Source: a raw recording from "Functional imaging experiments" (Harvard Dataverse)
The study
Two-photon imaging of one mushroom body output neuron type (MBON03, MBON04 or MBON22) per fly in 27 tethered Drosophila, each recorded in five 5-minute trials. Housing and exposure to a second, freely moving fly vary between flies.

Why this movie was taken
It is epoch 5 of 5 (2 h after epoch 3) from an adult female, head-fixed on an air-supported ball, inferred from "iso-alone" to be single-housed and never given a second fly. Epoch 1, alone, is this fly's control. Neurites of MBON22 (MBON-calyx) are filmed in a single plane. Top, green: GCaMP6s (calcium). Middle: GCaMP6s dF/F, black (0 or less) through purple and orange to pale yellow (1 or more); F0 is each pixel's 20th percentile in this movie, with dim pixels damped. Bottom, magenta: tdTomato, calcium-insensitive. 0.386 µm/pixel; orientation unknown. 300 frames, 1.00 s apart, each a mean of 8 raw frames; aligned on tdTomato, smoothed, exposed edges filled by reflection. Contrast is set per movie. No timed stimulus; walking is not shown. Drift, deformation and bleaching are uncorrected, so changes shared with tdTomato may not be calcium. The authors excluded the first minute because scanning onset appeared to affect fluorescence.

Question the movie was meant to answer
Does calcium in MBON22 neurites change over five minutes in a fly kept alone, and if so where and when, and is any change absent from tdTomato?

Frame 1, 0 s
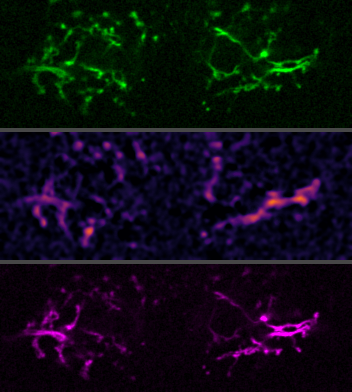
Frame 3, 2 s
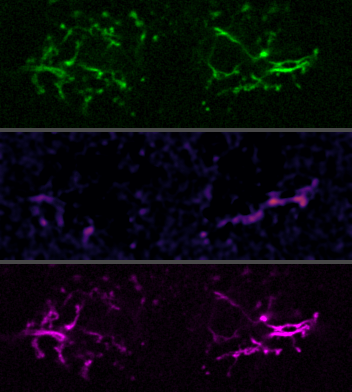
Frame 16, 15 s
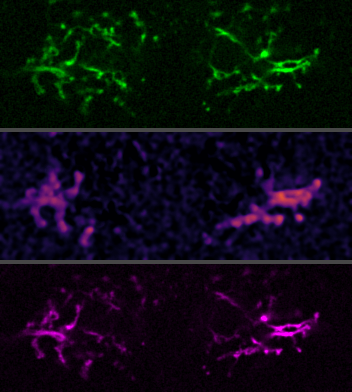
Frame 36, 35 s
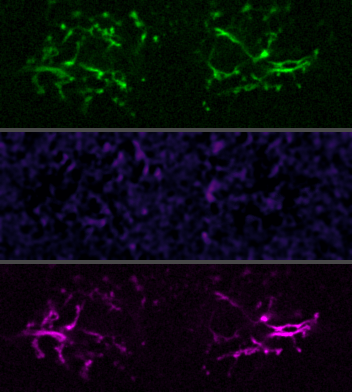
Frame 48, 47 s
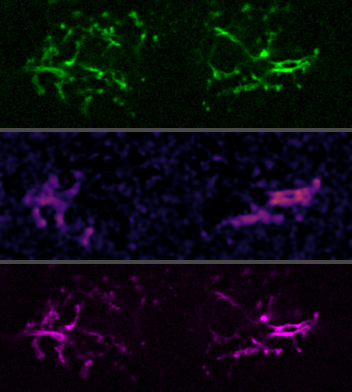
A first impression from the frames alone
Two sets of labelled neurites, each present in both arbors, carry nearly unrelated calcium signals. The frames show rich-only activity (15, 25, 47, 76 s), poor-only activity (188, 197, 274 to 275 s) and joint activity (206, 248 s), each matched across the two arbors. My earlier measurements gave left-right correlations of 0.99 (rich) and about 0.9 (poor), but only about 0.1 between sets. Such matching over about 66 µm, with mixing of sets inside each arbor, suggests two separately spiking sources that each project bilaterally. MBON22 has one cell per hemisphere with bilateral crepine terminals, so independent left and right MBON22 cells are one reading. That would be notable because paired cells are often assumed to share activity, and a single ROI would average two signals. Another labelled cell type remains possible.

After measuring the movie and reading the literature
One "MBON22" label, two separately active sets
In one fly, the fibres recorded as a single type of memory-centre output neuron split into two groups with different marker colour ratios and largely different activity, each matched across the two halves of the brain, so averaging the picture would mix two signals.

What is missing comes first. No single-cell labelling, soma or calyx view, volumetric motion correction or second fly was available, so cell identity is untested, and every count below concerns one fly.

MBON22 is described as one neuron per hemisphere, with dendrites in the calyx and terminals in both crepines. The first reader saw two groups of neurites, each present in both arbors. That is correct in 5 of 5 movies. Average tdTomato relative to GCaMP6s falls into two classes, with 7-13% of pixels between. Clustering GCaMP traces after tdTomato regression recovers the same map (AUC at least 0.998), as does each half-movie alone (10 of 10 halves, at least 98.4% agreement). In the main movie the rich set correlates 0.99 between arbors, the poor set 0.94, and the two sets 0.12-0.17 raw or 0.22-0.30 corrected. Left and right of one set contradict each other in 0 of 1,200 frames (rich) and 4 of 1,200 (poor), while the two sets take opposite states in 13-31 of 240 frames per movie.

Several measurements temper this. The sets share a weak positive component, and agree more often than they oppose. The poor set moves only 2-5%, and in epochs 1-2 its raw left-right match is absent (0.16, -0.07), appearing only after correction. Its left-right match stays below its same-side reliability, and in one arbor of epoch 3 neighbouring rich and poor neurites reach 0.44. Frame averaging and smoothing blur neighbours; they should blunt the split rather than create it, and nothing is projected.

Two separately active bilateral sources are therefore well supported in this fly. That they are left and right MBON22 is not. Such homologues should exchange places across the midline, or overlap; instead the rich set is lateral and the poor set medial in both arbors. This favours two neuron types, but moderately: the mirror score depends on placement, epoch 3 barely beats a shuffle, and five epochs are one anatomy. Labelling of extra MBON types according to reporter and insertion site is known and offers a plain cause; applying it here is inference, since the record names no driver. One neuron with two calcium compartments is less likely but not excluded.

The practical point is that one mask over this fly's 'MBON22' would average two signals. The same ratio map in other flies would help decide: a second type should keep the lateral-medial layout, whereas unequal expression in two homologues should vary.

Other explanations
1. Left and right MBON22 acting independently (about 25%). For: one cell per hemisphere, terminals bilateral in crepine; homologues may express reporters unequally; individual tiling could imitate mirror symmetry. Against: lateral/medial layout is kept, not exchanged, across the midline (moderate evidence).
2. One neuron or synchronous pair with two calcium compartments (about 10%). For: high resting calcium could lower tdTomato/GCaMP; a weak shared signal exists. Against: two ratio classes that do not overlap in any frame; 0.99 across the brain versus about 0.2-0.3 to neighbours.
3. Focus, drift or bleaching creating the whole split (about 2%). For: tdTomato PCs explain 49-91% of poor variance in epochs 1-3, and 22-84% of rich. Against: the split survives regression, differencing and half-movie clustering.
4. Bleed-through, scatter or smoothing: may explain intermediate pixels and the weak shared part, not the separation.
5. More than two cells, e.g. synchronous pairs within each set: not separable; k=2 was imposed, although further splitting poor did not separate left from right.
Remaining probability: other arrangements of separate cells.

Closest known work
Nearest: PMC4273437 (opened). One MBON-calyx/MB-CP1 per hemisphere, terminals bilateral in crepine, driver MB622B; which related MBON or off-target types appear depends on reporter and insertion site (shown for MB002B and MB005B). Same: a ready source of a second labelled type. Differs: anatomy only. Left as new: a functional and ratio-based separation within an 'MBON22' recording of one fly.
PMC10945696 (opened): off-target expression depends on reporter; older MBON04 drivers labelled other MBONs.
PMC11759409 (opened): general off-target and insertion-site caveats.
PMC13537232 (opened): larval left-right MBON pairs treated as one unit because overlapping axons cannot be resolved; larva, odour-evoked.
PMC7909955 (opened): catalogues MBON22; passages read give no left-right activity.
None of those opened separates sources by tdTomato/GCaMP ratio in MBON22 or reports independent left and right MBON22 activity.

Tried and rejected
Raw correlations in epochs 1-2: focus/bleach dominated. Lagged coupling between sets: best lags -5, 0, +6, -6, 0, no consistent lag. Calibre as cause of the ratio: weak. Frames 51-52 and 277: focus changes. Mirror symmetry as decisive: downgraded after placement and shuffle tests. Hidden left/right split inside the poor set: not found. Another fly: refused. Source paper: not found.

